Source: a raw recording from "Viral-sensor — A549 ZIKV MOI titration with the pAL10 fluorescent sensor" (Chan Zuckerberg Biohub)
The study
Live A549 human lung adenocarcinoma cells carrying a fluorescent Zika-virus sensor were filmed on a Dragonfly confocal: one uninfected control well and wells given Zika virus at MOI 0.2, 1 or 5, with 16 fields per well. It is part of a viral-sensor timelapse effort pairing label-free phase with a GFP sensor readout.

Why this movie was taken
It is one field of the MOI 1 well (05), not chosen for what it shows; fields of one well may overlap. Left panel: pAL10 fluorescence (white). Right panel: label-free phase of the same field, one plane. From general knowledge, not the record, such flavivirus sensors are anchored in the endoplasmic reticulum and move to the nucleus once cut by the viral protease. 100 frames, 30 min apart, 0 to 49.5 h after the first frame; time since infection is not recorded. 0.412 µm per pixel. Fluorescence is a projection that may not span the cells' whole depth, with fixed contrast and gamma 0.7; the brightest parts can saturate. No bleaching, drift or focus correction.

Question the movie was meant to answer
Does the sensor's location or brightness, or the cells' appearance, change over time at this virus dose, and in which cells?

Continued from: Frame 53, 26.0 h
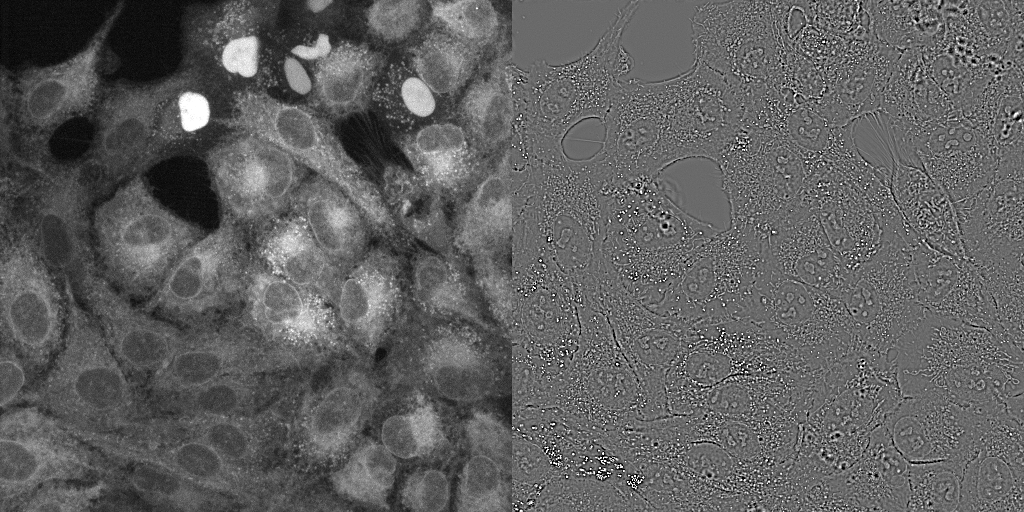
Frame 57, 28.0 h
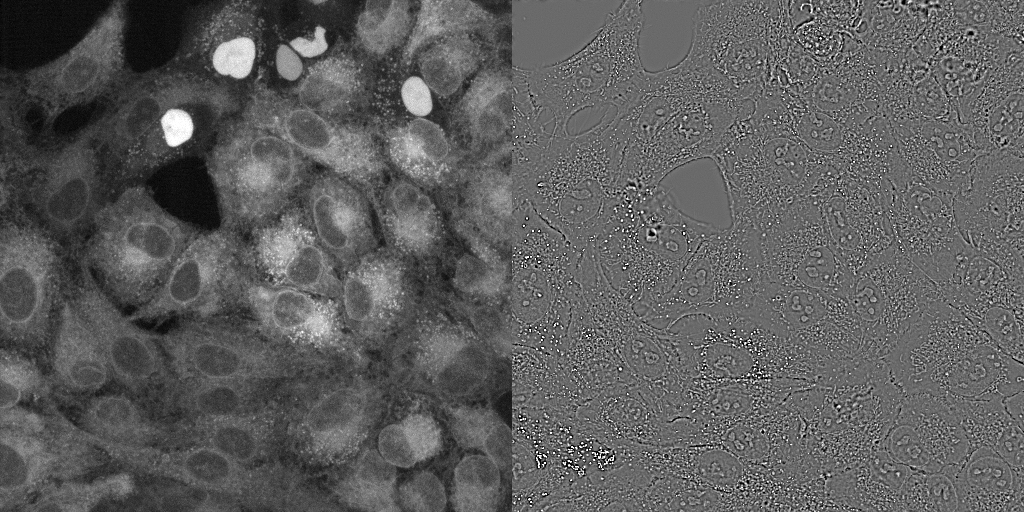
The uninvolved sheet is still dividing, while protease activity stays confined to established responders. The contracted cell left open at 26.0 h was in mitosis: two rounded bodies lie apart along its former axis by 26.5 h, and both respread into the cleared space. The upper daughter has a rimmed, lobed nucleus by 28.0 h, so the mottling at 26.0 h was probably chromosomes excluding sensor. As it spreads, the long spindle-shaped neighbour withdraws its tail and becomes compact.

A second division unfolds at the left: a dim cell shows an irregular dark central patch at 27.0 h, compact daughters beside a transient gap at 27.5 h, and two respreading cells by 28.0 h.

The filled nuclei remain bright in attached cells, with no convincing new responder. The gap-edge responder's nucleus shifts and becomes more compact, perhaps through waning cytoskeletal tension or early injury. The strongly punctate cells keep rimmed, darker nuclei, so their dense sensor still does not signal cleavage.

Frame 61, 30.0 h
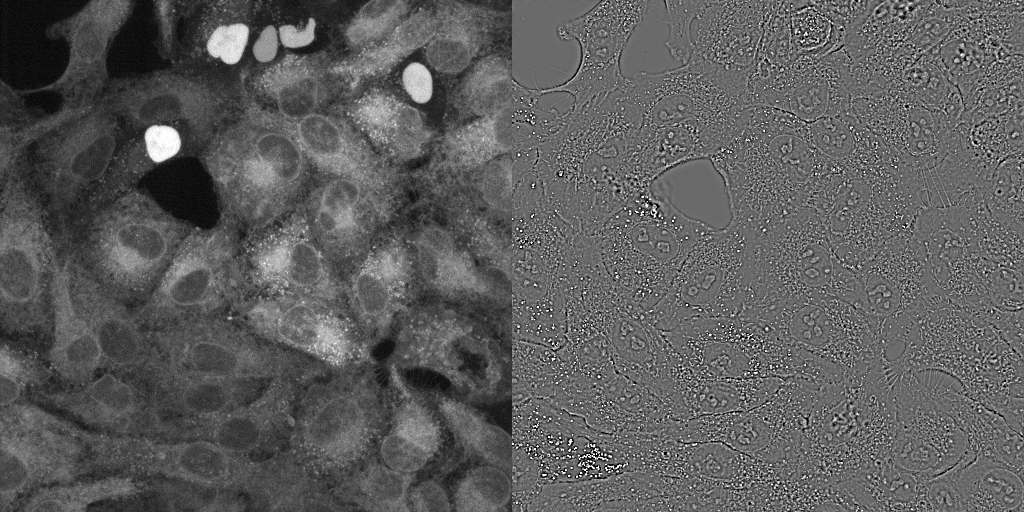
The sheet keeps cycling around a stable set of protease-positive cells. At the lower right, a punctate cell is still spread at 29.5 h, then contracts by 30.0 h. Irregular dark patches, probably condensed chromosomes excluding the ER-bound sensor, replace its nucleus, and retraction fibres cross the openings it leaves. Mitotic entry is the best reading, but no daughters are visible yet.

The established responders' nuclei stay filled in attached cells, and no new nucleus convincingly joins them. The topmost remains strongly hooked. The gap-edge responder's nucleus shifts toward the enclosed hole without shrinking further, which weakens my suggestion of early injury.

In the central cell, the sensor mass appears to divide the nucleus into separate dark lobes by 30.0 h. The organelle cluster may be deforming the nucleus or overlapping it; earlier indentations here reversed. The lobes do not fill, so there is still no protease readout.

At the large gap, an edge cell narrows into a stalk with ruffled protrusions, showing active motility.

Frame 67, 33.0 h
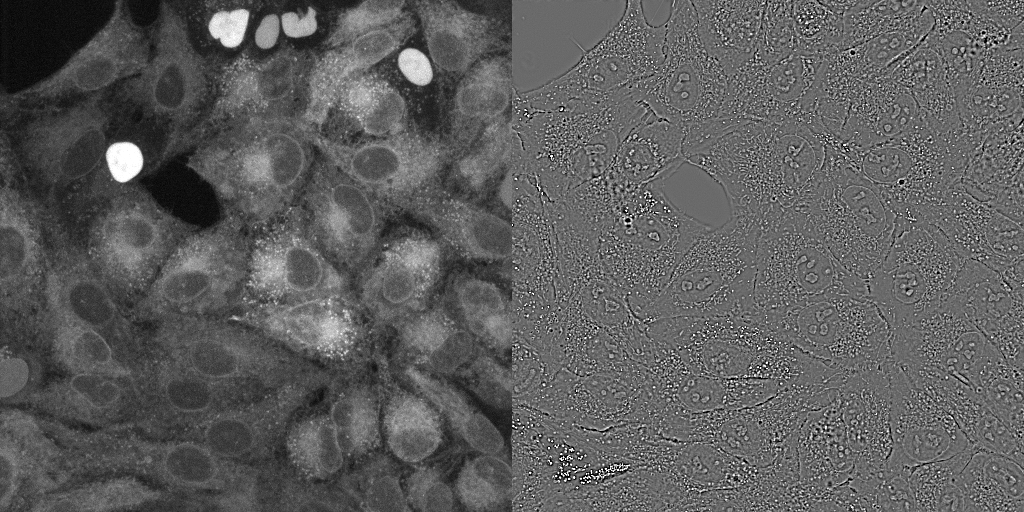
Division still dominates the sheet, but protease activity also starts in another resident cell. At the left margin, a punctate cell whose nucleus was rimmed and darker than its cytoplasm loses that rim from about 30.5 h and is evenly filled, modestly brighter than its cytoplasm, by 32.0–33.0 h. The same nucleus is visible at the border throughout, so this is new cleavage rather than arrival of a positive cell. At the right margin, part of another uniform, pale nucleus enters view from 31.0 h.

The lower-right punctate cell was in mitosis: it separates by 30.5 h, and two rimmed daughters are respreading by 31.0 h. A bright, punctate cell near the right margin contracts at 31.0 h and becomes two rounded bodies by 31.5 h. A broad cell in the lower sheet shows a rounded outline around dark, probably chromosomal, patches at 31.5 h. Its two daughters lie side by side at 32.0 h and have nuclear rims by 33.0 h, as neighbours close the openings.

The gap-edge responder's nucleus moves away from the enclosed hole and becomes smoother, arguing against progressive collapse. The central cell's separate lobes return to one rimmed oval by 31.0 h, favouring organelle overlap or reversible indentation over nuclear fragmentation.

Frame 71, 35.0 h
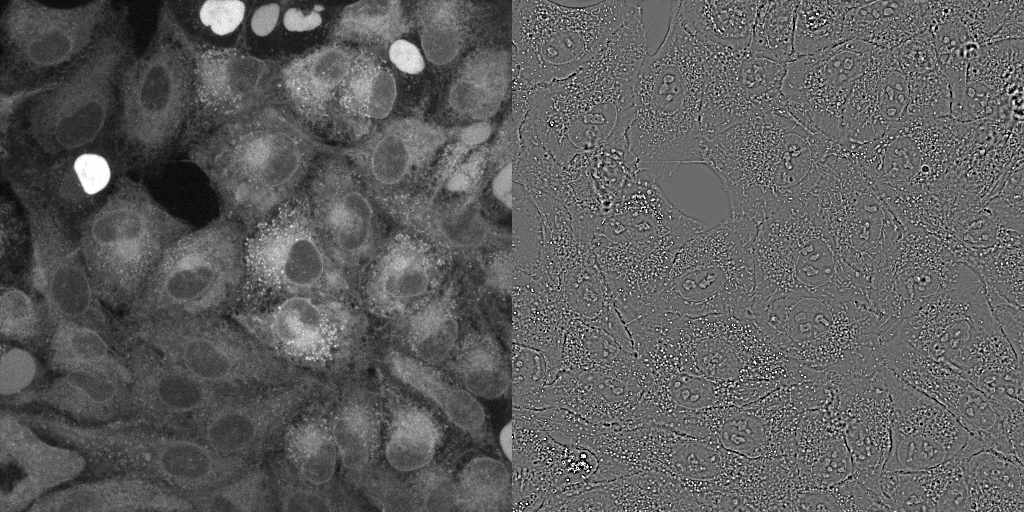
New protease-positive nuclei appear within a sheet that is still dividing. Near the right margin, in the place where the two rounded bodies of the 31.5 h division had respread, two pale patches emerge from 34.5 h. By 35.0 h the upper is a smooth, even oval nucleus and the lower a compact bright one beside punctate cytoplasm. They are probably the two daughters filling together about three hours after division, although overlapping neighbours leave a gap in the track. Other filled nuclei keep edging into view at the right margin, a lower one from 33.5 h, and those cells probably migrated in already positive.

The gap-edge responder's nucleus moves farther from the enclosed hole and its outline becomes angular again by 34.5–35.0 h, but it stays bright and uncondensed. Coarse granules surround it in phase, which could mean stress or vacuolation, yet the cell has not rounded up.

At the lower left, a cell has brightened and contracted around an irregular dark patch by 35.0 h, probably chromosomes excluding ER. Below the gap-edge responder, perinuclear sensor again seems to split one oval nucleus into two lobes without filling it, as with the earlier reversible indentations. Edge cells now cover the upper-left open space.

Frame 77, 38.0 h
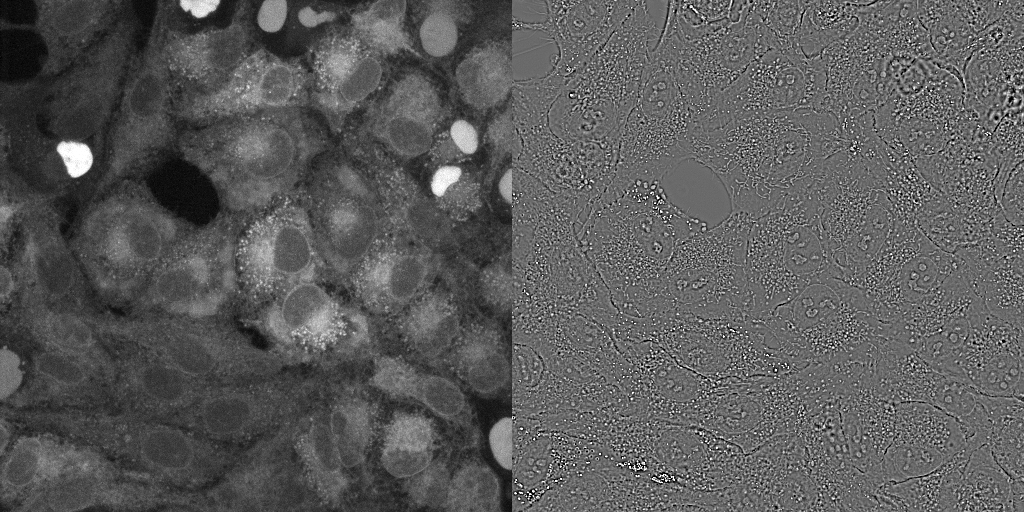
Responses and losses now overlap: recently filled nuclei brighten quickly, another cell starts to fill, and an established responder probably dies. Near the right margin, the two probable sister nuclei brighten sharply from 35.5 h. The lower one is flattened against a round, punctate body by 36.0 h and notched by 38.0 h, as if something beside it presses on the envelope. Their near-synchronous rise fits inherited infection, but two neighbours responding together is possible. Toward the upper right, another nucleus has lost its rim and fills more gradually, outshining its cytoplasm by about 37.0 h.

The oval-nucleus responder turns scalloped at 36.0 h, shrinks by 36.5 h, and its nuclear signal is gone at 37.0 h; by 37.5 h a refractile, ring-like body occupies the same place. Death with membrane rupture would release cleaved, soluble sensor this abruptly, though detachment from the imaged depth is possible.

The gap-edge responder's nucleus loses about a fifth of its projected area between 37.0 and 38.0 h and becomes notched, reviving possible injury. The cell beneath it regains one oval, unfilled nucleus. The lower-left contracted cell respreads, probably after mitosis, while the upper-left sheet reopens from 37.0 h.

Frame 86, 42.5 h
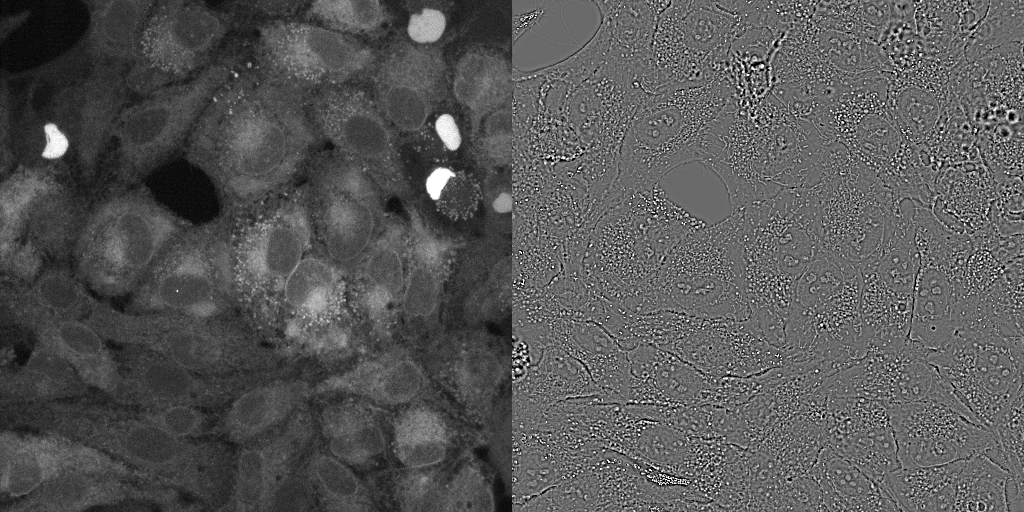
Infection-associated death probably becomes more common while the remaining cells still divide. At the left margin, a responder's nuclear signal persists to 41.5 h, then vanishes by 42.0 h as a refractile granular clump appears there. This fits membrane rupture releasing soluble, cleaved sensor. Near the top, a punctate cell with a rimmed nucleus pales slightly without clearly filling by 40.0 h, has contracted and blebbed by 40.5 h, and is in fragments by 41.0 h, so death can occur without a clear protease readout. Infection, aggregate stress or an unrelated cause are possible.

In the upper-right responder, the nucleus fills more brightly and becomes scalloped. Near the right margin, the notched nucleus hollows into a crescent against a round, punctate body, and the gap-edge nucleus keeps shrinking and bends. In other cells, nuclei typically become bean-shaped beside the Zika replication compartment [PMC8699624], but a collapsing cytoplasm could do the same.

The topmost responders move with their neighbours to the field's edge and are out of view by 41.5 h, so their fate is unknown. Lower in the sheet, a cell divides between 39.0 and 40.0 h; another, at left, shows chromosome-like patches at 40.0 h.

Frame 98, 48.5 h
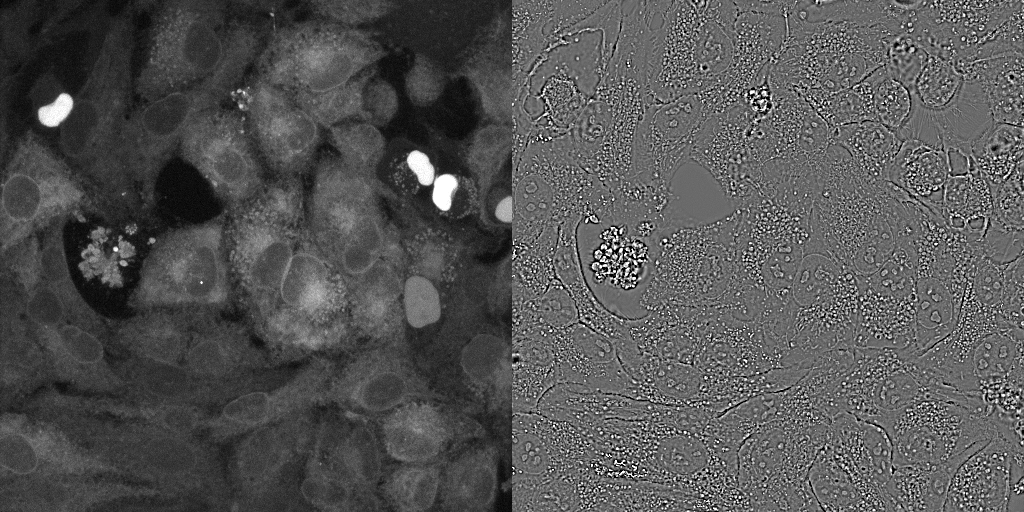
The sensor now catches protease activity starting in a resident cell as infection-associated losses continue. Right of the central cluster, a punctate cell still has a dark, rimmed nucleus at 43.5 h. The nucleus evens out by 45.5–46.0 h, outshines even the dense perinuclear mass from about 47.0 h, and holds roughly twice its 43.5 h signal by 48.5 h. This gradual filling, without rounding, fits progressive cleavage and nuclear import.

The upper-right responder's nucleus is still brightly filled at 44.0 h. At 44.5 h it is replaced by a smooth, rounded body at the field edge with dimmer sensor spread through it, and by 45.5 h only refractile material remains there. The nuclear barrier has probably failed as the cell rounds up and dies, although mitotic rounding or movement out of the field cannot be excluded. Beside the enclosed hole, a cell with an unfilled nucleus is intact at 47.0 h but a cluster of blebs by 47.5 h. This apoptosis-like death again lacks a protease readout, so its link to infection is uncertain.

The crescent nucleus near the right margin becomes compact and bean-shaped by 48.5 h, arguing against irreversible collapse. Unfilled cells still divide: a broad cell with chromosome-like patches at 45.5 h yields two daughters by 46.5 h, rimmed by 47.5 h.

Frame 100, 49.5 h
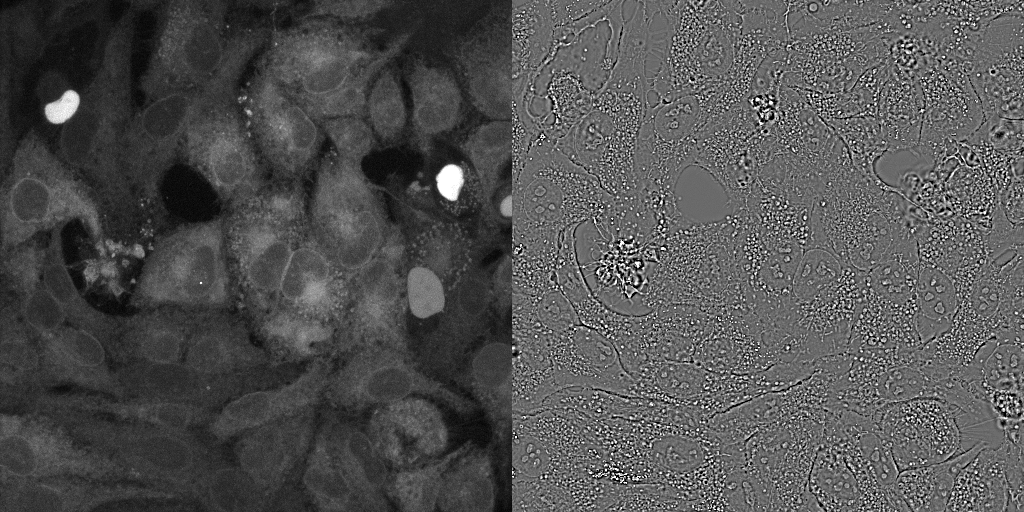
Another protease-positive cell near the right margin probably dies, while its partner survives. Two intensely filled nuclei lie side by side at 48.5 h. By 49.0 h the upper one's signal is gone, leaving a few sensor fragments, a dark opening and granular material in phase. Loss of the whole nuclear pool within one 30 min interval, with no intermediate dimming seen, fits membrane rupture releasing soluble sensor, though detachment is possible. The partner stays bright and its nucleus becomes rounder.

The resident cell that recently filled keeps an even nucleus amid cytoplasmic puncta. The blebbed cell by the hole collapses into shrunken fragments, as expected late in apoptosis.

Division continues: above the lost cell, two rounded bodies, probably daughters, respread by 49.0 h, and at lower right a cell rounds around dark, probably chromosomal, patches by 49.5 h. At the end, protease activity remains confined to a minority, several responders have been lost, and most cells keep unfilled nuclei.

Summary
These A549 cells hold the sensor in the ER and nuclear rim; active Zika protease should cut it free to enter the nucleus. At first the sheet divides, migrates and closes its gaps, with nuclei darker than their ER, and mitotic rounding causes most changes in sensor brightness. The first nuclear rise starts at about 11 h, near the right margin, and matches the cytoplasm by 13.0–13.5 h. The gap-edge cell fills by 16.0 h, and so do both daughters of a cell that divided at 14.5–15.0 h; more fill by 20.5 h. Later starts are scattered: a left-margin resident at 30.5–32 h, a probable sister pair from 34.5 h, an upper-right cell by 37.0 h and a central resident at 43.5–48.5 h. Responders often show bent or notched nuclei and little cytoplasmic sensor beyond puncta. At least five abruptly lose their nuclear signal, at 22.0, 37.0, 42.0, 44.5 and 49.0 h, probably by death with membrane rupture. Most cells remain unfilled, and some are still dividing at the end. This staggered minority response fits unequal infection or replication, though infection itself is never labelled.

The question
Largely yes for location. Nuclei are dark at 0.0 h, and several are filled at 22.0, 33.0 and 49.5 h; single cells can be followed filling at 10.5–13.5 h and 43.5–48.5 h. No comparable nuclear filling was seen in frames sampled across two uninfected fields, while one MOI 5 field filled many more nuclei, so infection and probably its protease drive the change; three wells cannot establish dose dependence. Brightness alone misleads: mitotic and punctate cells are also bright, and punctate cells occur in the uninfected fields too. Appearance changes as well: nuclei deform, and from 22.0 h some responders are replaced by refractile remains. Infection time is unknown, and cells crossing the borders prevent a reliable count of responders.

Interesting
1. Responding nuclei bend, hook or notch, and some recover: the crescent at 42.5 h is bean-shaped by 48.5 h. In other work, nuclei become bean-shaped beside the Zika replication compartment [PMC8699624], but unfilled nuclei indent here too, so the cause is uncertain. Label NS3, double-stranded RNA, microtubules and the lamina, then depolymerise microtubules; movement of the compartments themselves can be microtubule-independent [PMC10754076].

2. Responder fates diverge. The gap-edge responder stays positive from about 15.0 to 49.5 h without a visible division, though its nucleus shrinks to roughly half its area between 37 and 43 h. Others lose signal roughly 8 to 18 h after filling begins; with a similar A549 reporter, more than half of infected cells died within 16 h [PMC5850402]. Even the probable sisters that filled from 34.5 h differ, one lost by 49.0 h and one surviving. Viral load or cell-cycle arrest could explain this. I am fairly confident of the contrast, less so of the cause. Combine lineage tracking with a cell-cycle reporter, a membrane-impermeant dye and endpoint viral RNA staining.

3. Two cells fragment without clear nuclear filling, by 41.0 and 47.5 h. Bystander death, infection without detectable cleavage, or sensor toxicity are possible. The deaths look likely, but a viral link is weak. Count such deaths in uninfected wells, with a caspase reporter and viral-antigen staining.

